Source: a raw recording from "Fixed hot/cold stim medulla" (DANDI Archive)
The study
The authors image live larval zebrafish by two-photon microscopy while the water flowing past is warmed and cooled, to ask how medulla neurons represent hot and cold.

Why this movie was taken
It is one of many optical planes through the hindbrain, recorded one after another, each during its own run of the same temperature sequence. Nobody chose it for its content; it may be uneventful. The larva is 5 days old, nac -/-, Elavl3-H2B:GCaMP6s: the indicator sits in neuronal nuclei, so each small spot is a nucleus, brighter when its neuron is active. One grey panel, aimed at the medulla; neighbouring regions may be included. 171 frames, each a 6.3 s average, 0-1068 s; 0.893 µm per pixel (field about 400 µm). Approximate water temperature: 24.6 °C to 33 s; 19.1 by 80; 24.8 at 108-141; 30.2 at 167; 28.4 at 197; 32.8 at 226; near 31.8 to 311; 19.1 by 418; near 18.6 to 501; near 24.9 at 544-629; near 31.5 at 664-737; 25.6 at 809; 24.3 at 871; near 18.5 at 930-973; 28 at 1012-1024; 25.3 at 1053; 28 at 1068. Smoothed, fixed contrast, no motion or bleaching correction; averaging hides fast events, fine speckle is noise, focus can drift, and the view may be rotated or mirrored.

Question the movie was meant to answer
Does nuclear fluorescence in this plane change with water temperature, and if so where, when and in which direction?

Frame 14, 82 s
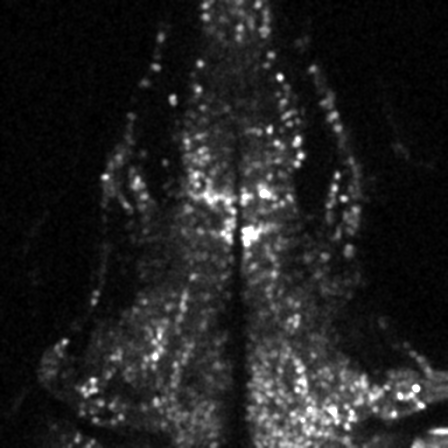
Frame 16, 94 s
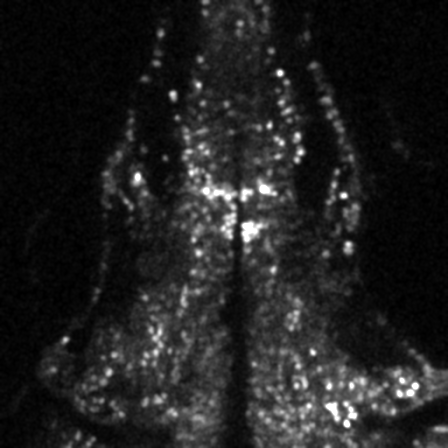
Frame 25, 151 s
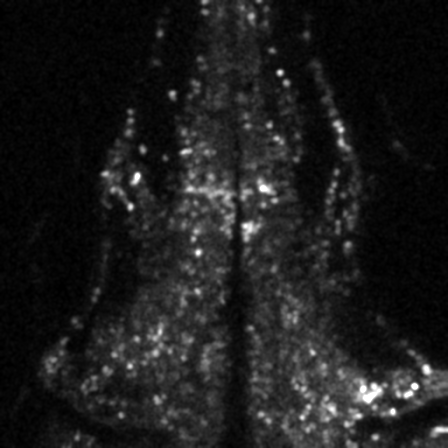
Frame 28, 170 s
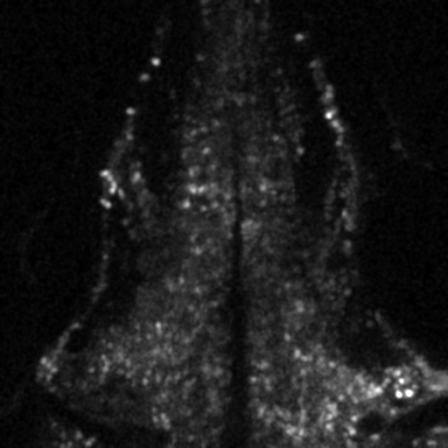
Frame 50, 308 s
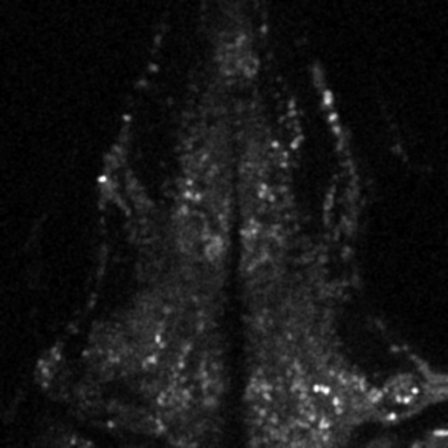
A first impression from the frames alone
Midline flare occurs at two cold lows reached from about 24-25 °C, but not in the long cold hold reached from about 32 °C. Seen: the midline groups, transverse band and caudal nuclei are intense at 82-138 s and 924-986 s. From 427 to 515 s, near 18.6 °C, the midline group is only moderate and the band and caudal nuclei are absent or faint. The listed temperatures imply similar average cooling rates for the first and second descents (about 0.12 °C/s), so neither absolute cold nor rate alone separates them. The immediately preceding temperature does: an intermediate hold in both flare cases, a hot hold in the other. Inference: either cold is coded relative to recent temperature (adaptation, or drive that depends on starting temperature), or tissue position is strongly history-dependent and the hot start left the plane elsewhere. My notes call the flare mostly displacement without asking why equal cold fails to bring the plane back.

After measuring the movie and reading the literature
Midline flare likely mixes focus shift and activity
A bright midline pattern in one fish hindbrain recording came on at two of three coolings, but it outlasted the cold and changed together with the whole image, so a shift in focal depth is the likeliest main cause, although a burst of nerve cell activity is not ruled out.

What is untested comes first: no depth stack, structural marker or tail record exists for this movie, so neither displacement nor activity can be proved as the cause of the flare.

The first reader saw medullary midline nuclei and a transverse band flare at two coolings from about 24-25 C, but not in a cold hold reached from about 32 C. That is in the pixels: 2 of 2 against 0 of 1, in one movie.

It is not a plain cold response. It appears within one 6.3 s frame, stays bright after the water returns to 24.8 C, rebounds near 29.4 C, and goes off and on again while the water stays near 18.6 C. In 4 of 4 rises the image beside the medulla changes as well; an index of that change explains 90% of midline variance, temperature 22%. Strips strictly left and right of the medulla agree in held-out frames (r 0.74 and 0.84). I think a shift in depth is the main cause, at about 70%.

Checking that reading weakened it. A pure change of plane should remove about as many nuclei as it adds. At the two onsets 6% of visible nuclei were lost, above 0-1% in the preceding frame pairs, yet 42% and 38% of the nuclei then visible were new. Some real activation probably accompanies any displacement, and a burst alone remains possible. The left strip hardly changes at the 949-968 s return, single lateral nuclei behave inconsistently, and plane 18 gives no depth match.

I also tested start temperature in nuclei chosen without regard to response. Nuclei responding to coolings 1 and 3 but not 2 number 53 of 426 here, 43 of 373 in plane 12 and 51 of 358 in plane 6. In plane 18 of the same larva there are 0 of 289, and in two other larvae 3 of 231 and 3 of 389. Cooling from hot gives the smaller response in 3 of 6 movies and the larger in 3 of 6. So a general rule is not supported, but a preference in some nuclei of fish 94 is not excluded; depth mismatch and a hot-raised baseline could imitate it. A rule for tissue position is not shown either: planes 12 and 18 do not switch at these times.

The nearest papers opened are PMC7318612, on axial motion mimicking activity, and PMC8374708, on mouse cooling cells largely invariant to baseline. No source paper was found. Averaging 15 raw frames hides the order of movement and activity, and the lack of motion correction lets displacement pass as signal. What remains is mainly a caution about single-plane tuning.

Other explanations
(a) Population burst, for example with a swim or struggle, without much displacement: about 20%. Needs a tail record or structural marker; neither available. For: gains far exceed losses; fish 71 shows a large transient brightening at 119-126 s. Against: about 70 s persistence, nuclei loss above same-time planes.

(b) Cold coded relative to recent temperature, as cause of this flare: about 5%. Needs the same nuclei in the same plane in all coolings; the flare plane was not sampled in cooling 2. For: 2 of 2 versus 0 of 1. Among nuclei with matching local image (correlation above 0.5), those responding to coolings 1 and 3 but not 2 number 53 of 426 (main), 43 of 373 (plane 12), 51 of 358 (plane 6). Against: 0 of 289 (plane 18), 3 of 231 (fish 92), 3 of 389 (fish 71). The reverse group (2 only) numbers 22, 24, 16, 57, 48, 56 in that order (main, 12, 6, 18, fish 92, fish 71). Flare at 24.8 C and near 29.4 C also speaks against it. A weaker start-temperature preference in some fish 94 nuclei is not excluded; a hot baseline and imperfect depth matching could also produce it.

(c) A repeatable rule that a hot start moves the tissue elsewhere: about 5%. Slow y-drift is similar across runs, but planes 12 and 18 of this fish show no such switch at 82 or 924 s.

(d) Splice, bleaching or display scaling: under 1%; contrast is fixed and changes reverse.

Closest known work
PMC7318612 (opened, passages read): axial shifts of several microns distort two-photon activity signals in awake mice; corrected with a reference volume and vessel channel. Same: depth change can mimic activity. Differs: mouse synapses and running, with measured depth; here larval nuclei and water temperature, depth inferred.

PMC8374708 (opened, passages read): mouse lamina I cooling responses adapt in stable cold and are set by end temperature, largely invariant to baseline. Same question. Differs: species, region, ramp speed. It does not decide the zebrafish case.

PMC13171105 (opened, passages read): mouse cold-selective lamina I neurons; no start-temperature comparison in the passages read. PMC10624821: abstract only, fly thermosensory ON responses.

Left as new: no general principle; only this instance in one recording.

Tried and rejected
Withdrawn from the first draft: that the start-temperature idea 'fails in 5 of 5 movies'. Responses to cooling 2 exist in the other movies but are smaller than to cooling 1 in planes 12 and 6. Also withdrawn: 90% likelihood of displacement; more bright lateral pixels appear than vanish (209 against 98; 284 against 158), and nucleus turnover is just as one-sided.

Absolute depth from planes 12 and 18: not obtainable. Single lateral nuclei as depth markers: unreliable. Pixels chosen on one cooling favour that cooling, so response-independent nuclei were counted. Large y-shifts (up to 5-6 px) occur after the first onset, not at it.

Processing: each frame averages 15 raw frames, so a faster sequence of movement and activity is hidden and depths can mix within a frame. No projection over depth was made. Smoothing and the display ceiling compress bright values; neither can create a switch absent from the raw data, but absent motion correction can let displacement pass as brightness.

